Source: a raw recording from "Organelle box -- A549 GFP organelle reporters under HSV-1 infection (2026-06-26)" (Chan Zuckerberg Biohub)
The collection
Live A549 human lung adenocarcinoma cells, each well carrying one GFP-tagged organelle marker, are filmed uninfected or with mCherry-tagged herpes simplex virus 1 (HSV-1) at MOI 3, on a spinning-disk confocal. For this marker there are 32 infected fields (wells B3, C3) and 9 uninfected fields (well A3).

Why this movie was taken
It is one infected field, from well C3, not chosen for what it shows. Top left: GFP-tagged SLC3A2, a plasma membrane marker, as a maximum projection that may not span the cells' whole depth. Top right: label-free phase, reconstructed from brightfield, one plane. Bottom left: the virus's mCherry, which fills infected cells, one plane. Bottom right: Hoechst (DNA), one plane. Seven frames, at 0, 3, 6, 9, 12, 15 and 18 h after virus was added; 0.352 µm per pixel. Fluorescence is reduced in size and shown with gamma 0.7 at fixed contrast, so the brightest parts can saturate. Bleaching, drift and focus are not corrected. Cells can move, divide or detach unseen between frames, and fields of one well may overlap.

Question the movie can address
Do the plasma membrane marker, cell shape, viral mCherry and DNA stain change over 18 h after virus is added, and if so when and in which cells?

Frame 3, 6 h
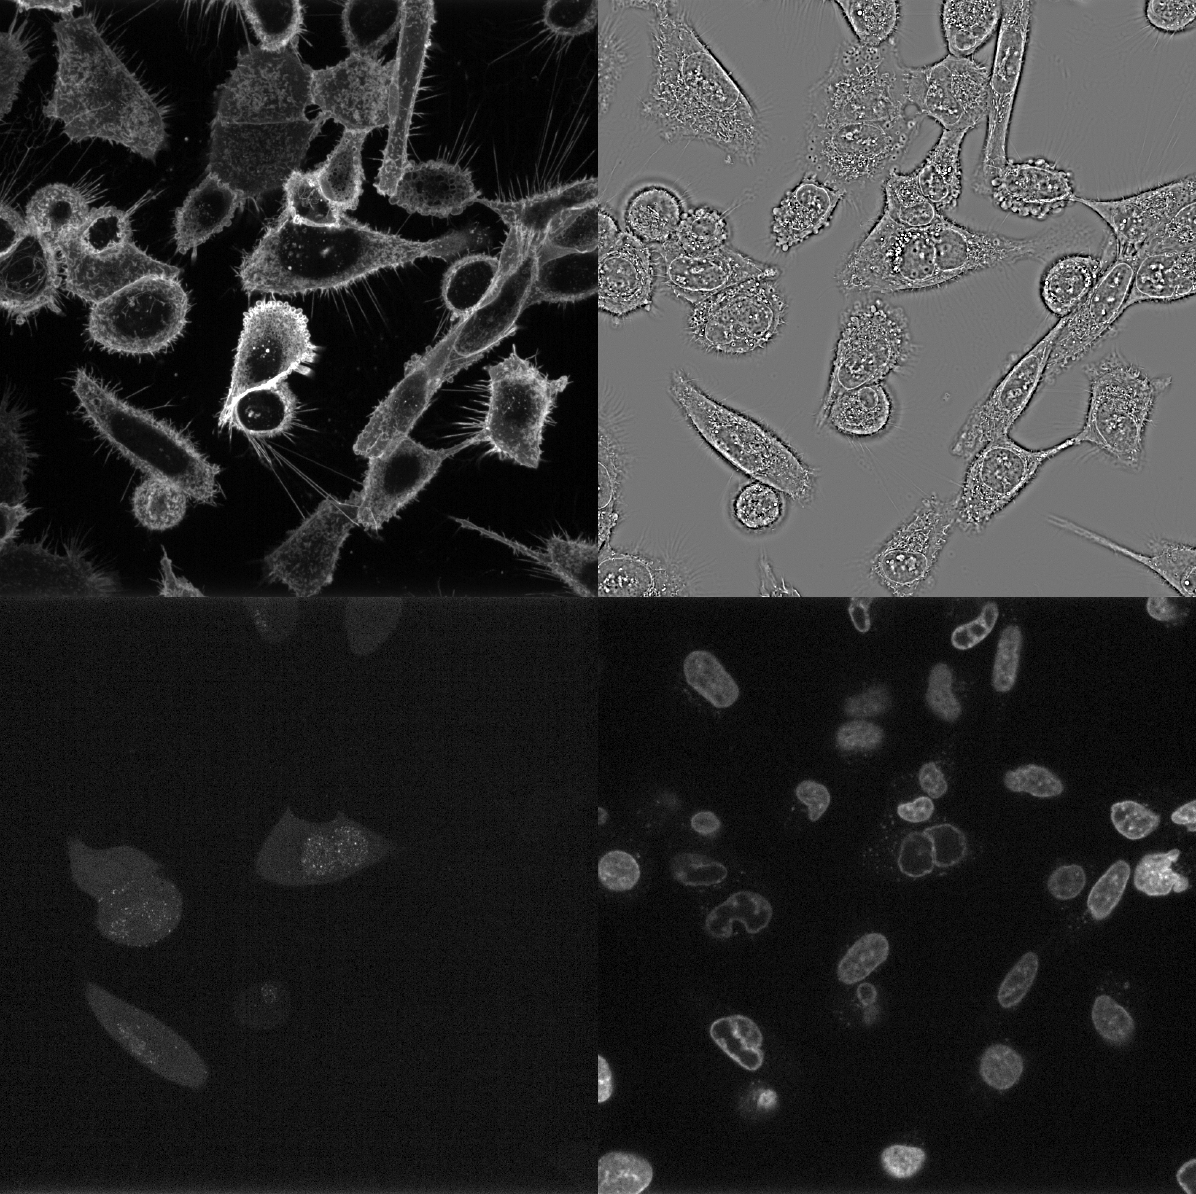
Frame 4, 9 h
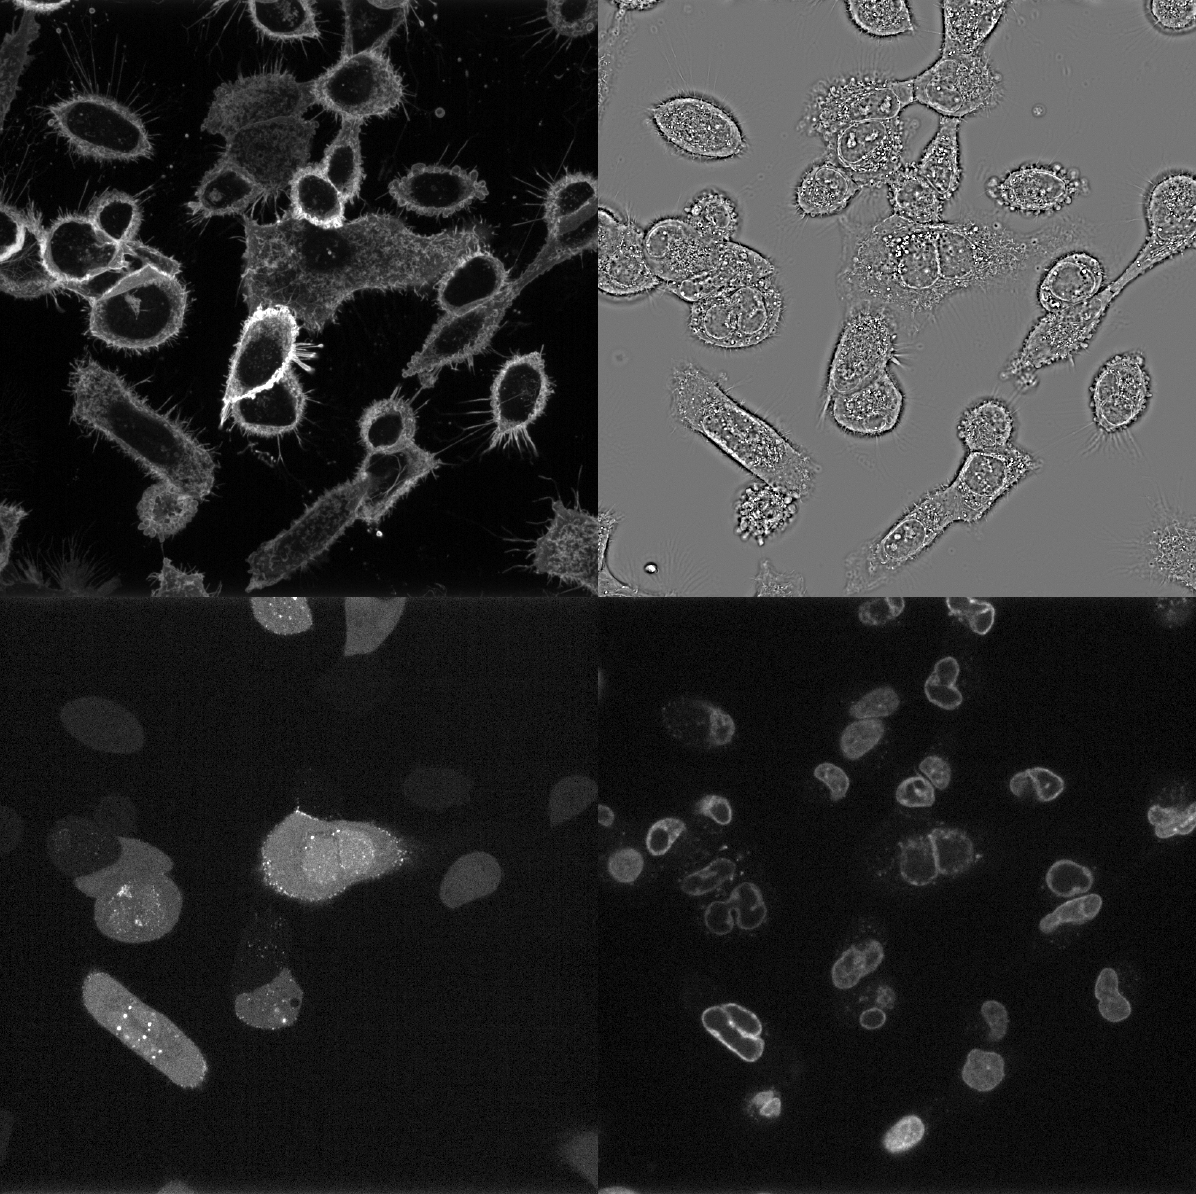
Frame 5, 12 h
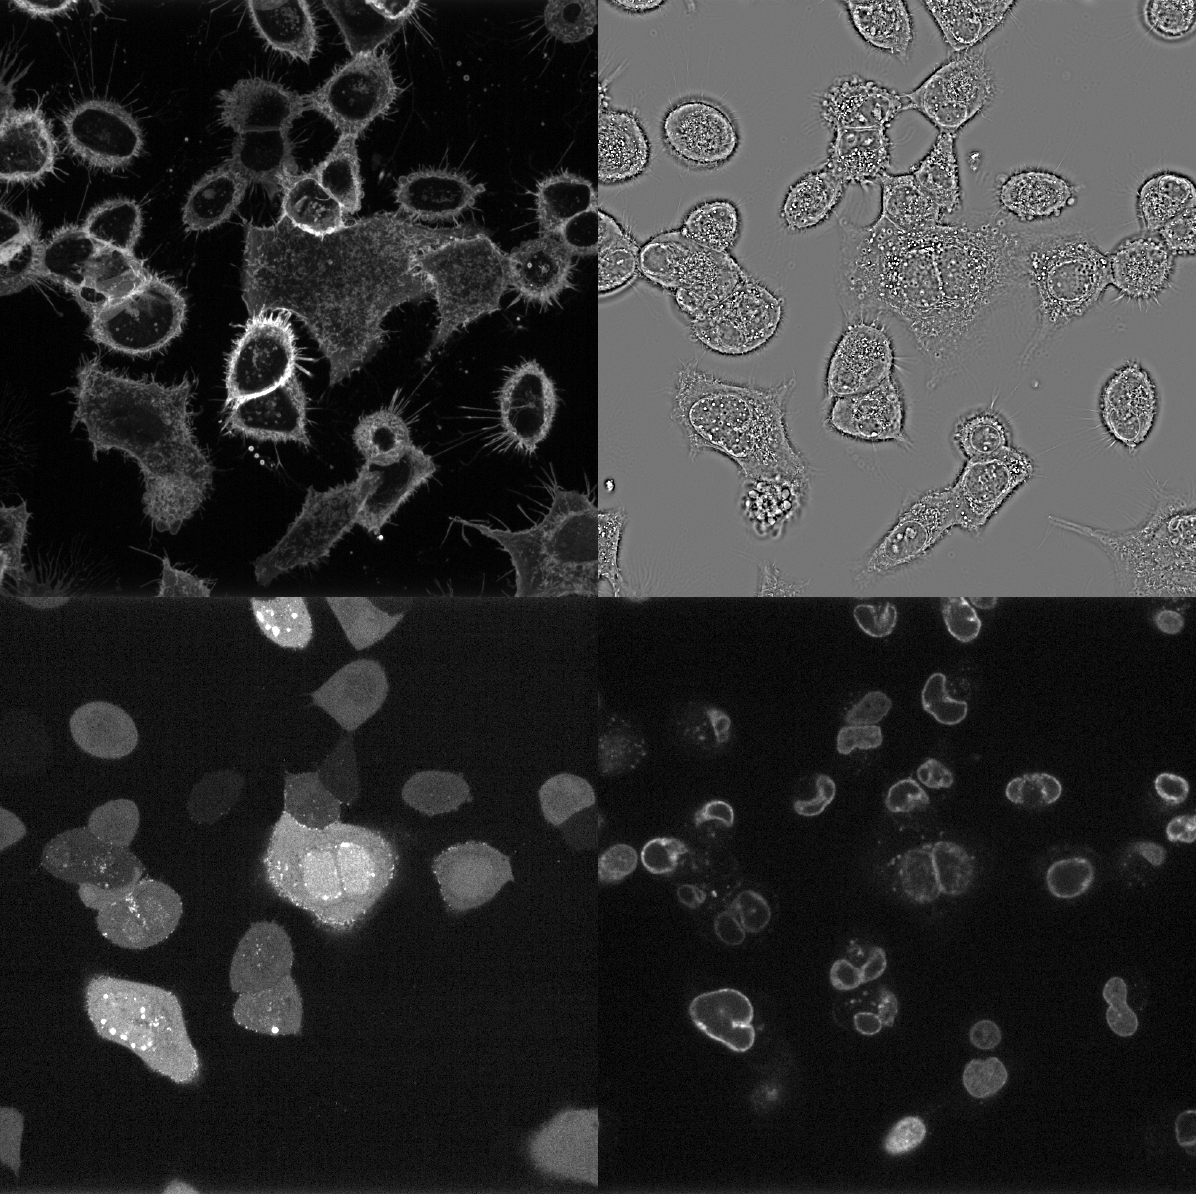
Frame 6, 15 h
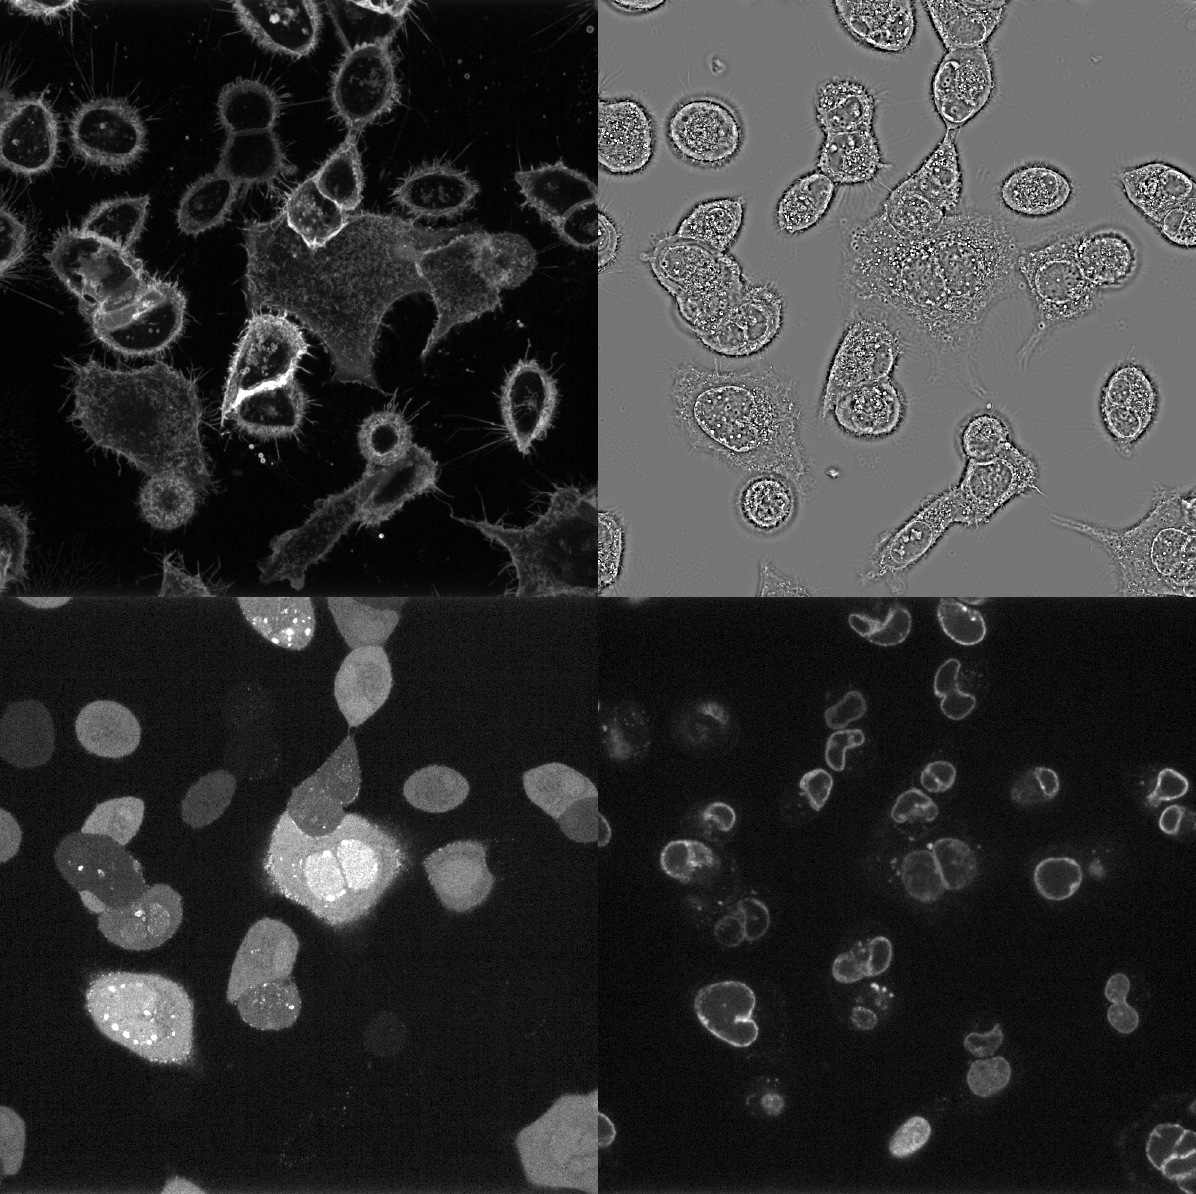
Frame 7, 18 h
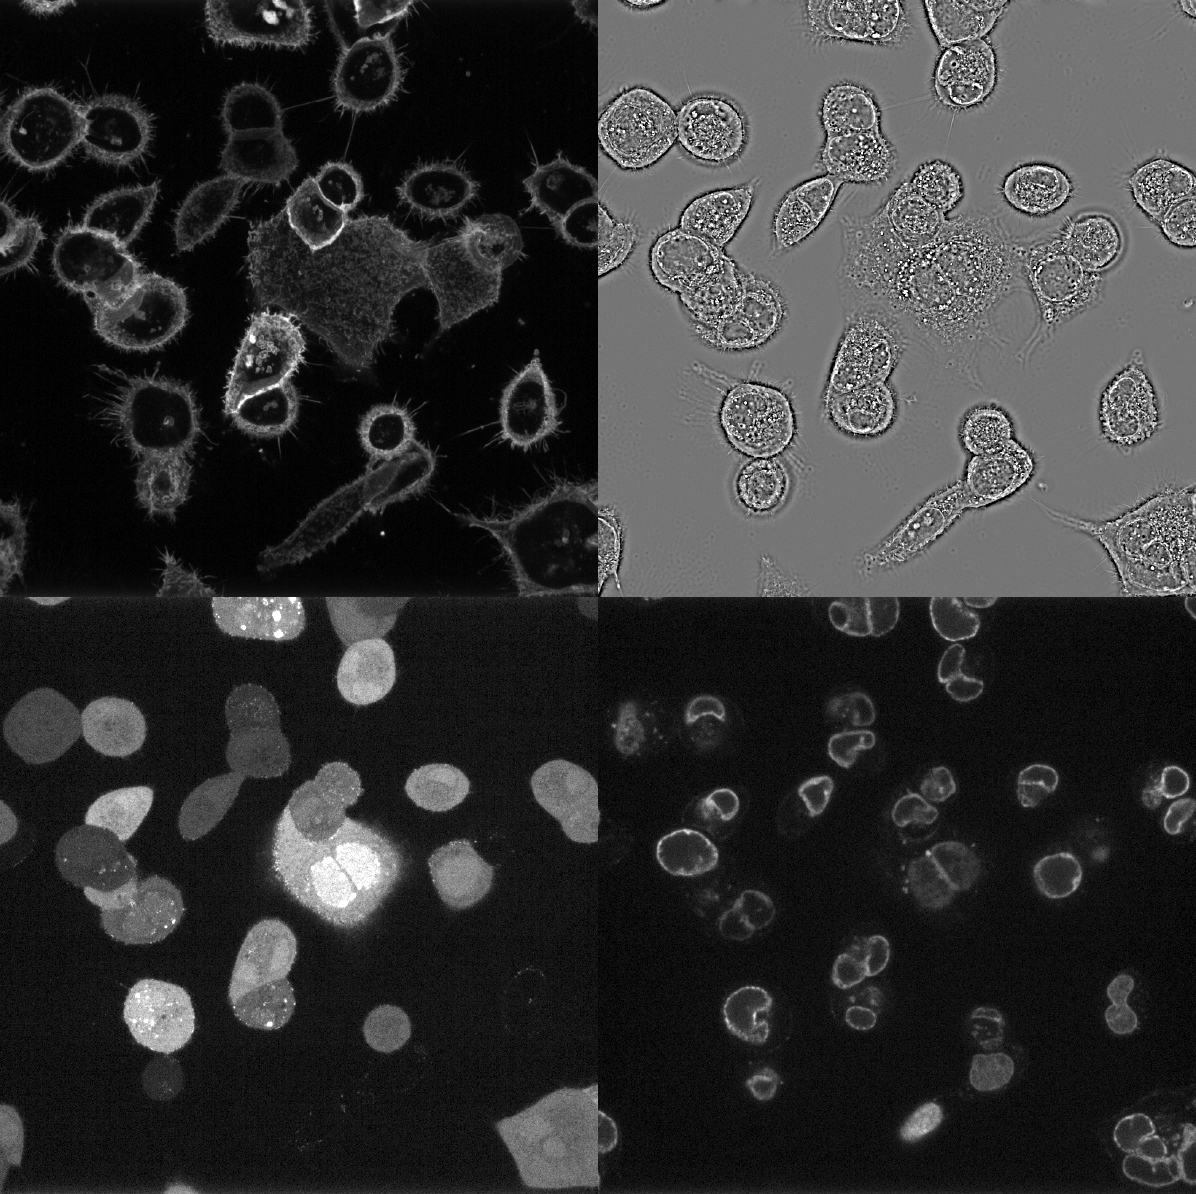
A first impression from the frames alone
Two infected cells respread after the early retraction and then stay flat in nearly fixed outlines while most infected cells contract. Seen: the binucleate cell narrows by 3-6 h, becomes a broad sheet by 9 h and stays broad to 18 h with the highest mCherry in the field. Its neighbour, a compact oval at 9 h, is a flat polygon at 12 h. The concave arc between them is much the same from 12 to 18 h. Known: HSV-1 usually rounds cells and weakens adhesion. Inference: strong viral expression does not by itself cause rounding. These cells may re-form stable adhesions, lose contractility, or be joining at their shared border. The near-fixed arc suggests that edge turnover has slowed. Two cells cannot show how common this is.

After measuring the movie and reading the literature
Some herpes-infected cells shrink, then flatten again
Among 25 hand-picked lung cells carrying a herpes virus reporter, 6 shrank and then clearly spread out again (11 by a looser cut-off) while 14 stayed contracted, so shrinking in this infection is not always one-way, though what makes some cells spread again is untested.

What was not tested comes first. Nothing here shows that the virus causes respreading: mCherry rises in all infected cells, only two reporter-negative cells could be measured, and there is no adhesion, actin or force channel.

What is seen is that contraction can reverse. In a field whose membrane cover falls from 0.79 to 0.28 while two uninfected fields fill to 0.95-1.0, the central binucleate cell shrinks from 2793 to 1048 µm² by 6 h and spreads to 2331 by 12 h, with 2040 left at 18 h. Its neighbour goes from a compact oval to a polygon of about twice the area between 9 and 12 h. A third infected cell spreads from 442 to 1077 µm² and then rounds to 513, so respreading does not guarantee staying flat.

Across four infected fields I followed 25 reporter-positive cells with usable outlines, picked because they could be tracked. Six regained at least 1.8-fold of their smallest area and 11 at least 1.5-fold; 14 did not. The clear cases lie in three of the four fields; B3_1 has only borderline ones. These counts are not frequencies.

GFP is a projection that can miss the top or base of tall cells, which makes rounded cells look smaller and inflates the ratios. The separate phase channel confirms thinning clearly in three of the six (neighbour, third cell, C3_15 V), weakly in the binucleate cell and U, and not in W. The images also show the binucleate cell flattening. Excerpting to 3 h steps could hide turnover and swap identities.

Two first-stage inferences fail or weaken. Edge stability is not special, since contracted cells overlap as much between frames. Joining is disfavoured by unequal mCherry and a persistent border. Re-adhesion and loss of contractility remain untested, alongside recovery from an early virus-independent stress. In four of the six clear cells the minimum came before mCherry was visible, which fits recovery as well as a viral programme.

The record reports none of this. The nearest paper opened, PMC5215335, shows HSV-1 pUL7-pUL51 stabilising adhesions and slowing rounding. Early rounding with late flattening is cited for vaccinia in PMC6249643. What is left as new is small: individual HSV-1-infected cells reversing a contraction, not found in ten searches of open titles and abstracts. An unbiased count in all 32 fields, aligned to reporter onset and compared with reporter-negative cells, would settle how common it is and whether it tracks the virus.

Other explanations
1. Recovery from a transient early contraction (entry, inoculum or innate response) not driven by later viral genes. For: minimum precedes visible mCherry in 4 of 6. Against: weak; 2 of 2 reporter-negative cells measured did not respread. About 30%.
2. Passive flattening after loss of actomyosin tension, or into space freed by neighbours. Not tested; no suitable channel. About 25%.
3. Active re-adhesion under viral expression (first reader's adhesion idea). Not tested. About 25%.
4. Cell fusion at the shared border: disfavoured. The cells touch at 9 h, but mCherry appears 3 h later in the neighbour and stays below the binucleate centre; a GFP border persists at 15-18 h. A late pore under the thin lamella is not excluded. About 3%.
5. Mitotic rounding and respreading: disfavoured, nucleus number unchanged with rim chromatin. About 3%.
6. Projection, focus or outline artefact: excluded for B, C and V by phase rim, unlikely for A, not excluded for W and the x1.5 cells. About 5%.
7. Wrong identity across 3 h gaps: unlikely for A and C, possible for B and W. About 4%.
Remaining probability: unlisted causes. Size or extra nuclei may matter (A is binucleate, U multilobed), but B, V and W look mononucleate; not tested.

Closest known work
NEAREST OPENED: PMC5215335 (Albecka et al. 2017; passages). HSV-1 pUL7-pUL51 sits at focal adhesions and stabilises them; mutants lacking it round faster than wild type. Same: viral support of attachment during infection. Differs: the passages read report fixed cells and maintained shape or slower rounding, not contraction then respreading.
PMC6249643 (opened at passages): HSV-1-GFP in HeLa shows cytopathic effect from 8-10 h, with no respreading in the passages read; it cites earlier vaccinia work for cell rounding early and flattening late. Same sequence, different virus.
PMC5425256 (abstract only): vaccinia F11 drives early ROCK-dependent contraction.
PMC5850386 (opened at passages): alphaherpesvirus US3, stress-fibre loss and protrusions; mechanism lead only.
LEFT AS NEW: only that single HSV-1-infected cells reverse their contraction (6 clear of 25 picked cells). Ten searches of open titles and abstracts gave no such HSV-1 report; closed literature was not reached.

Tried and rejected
- Leaked automatic outlines (A at 0, 3, 18 h; C at 0, 15 h; D at 12-18 h; E at 6 h; a check: B3_1 c and g at 12 h, B3_6 a at 9 h, d, e, i) were not used at those frames; main D, C3_15 S, B3_1 c, B3_6 c, d, e, i are left out of the count. A check's automatic tally for A and C includes leaks, so hand outlines replace it.
- Ratio artefacts: main E (1.58), B3_6 b (1.87) and c (1.64) come from ring-edge jumps or merging; not counted as respreading. B3_1 f (1.5-1.7) lost a tip at 12 h.
- Negative test: phase rim does not support W and only weakly supports U. Phase standard deviation did not discriminate.
- Counter to 'thicker rims in all contracted cells': main G reads -22 at 6-9 h although contracted.
- Fixed-edge claim: not specific.
- Drift: a few px by GFP and Hoechst, phase 0-3 h estimate failed.
- mCherry-area correlation not computed: one plane, gamma-scaled, non-random cells. Uninfected fields not scored cell by cell.
- W and V outlines are approximate.

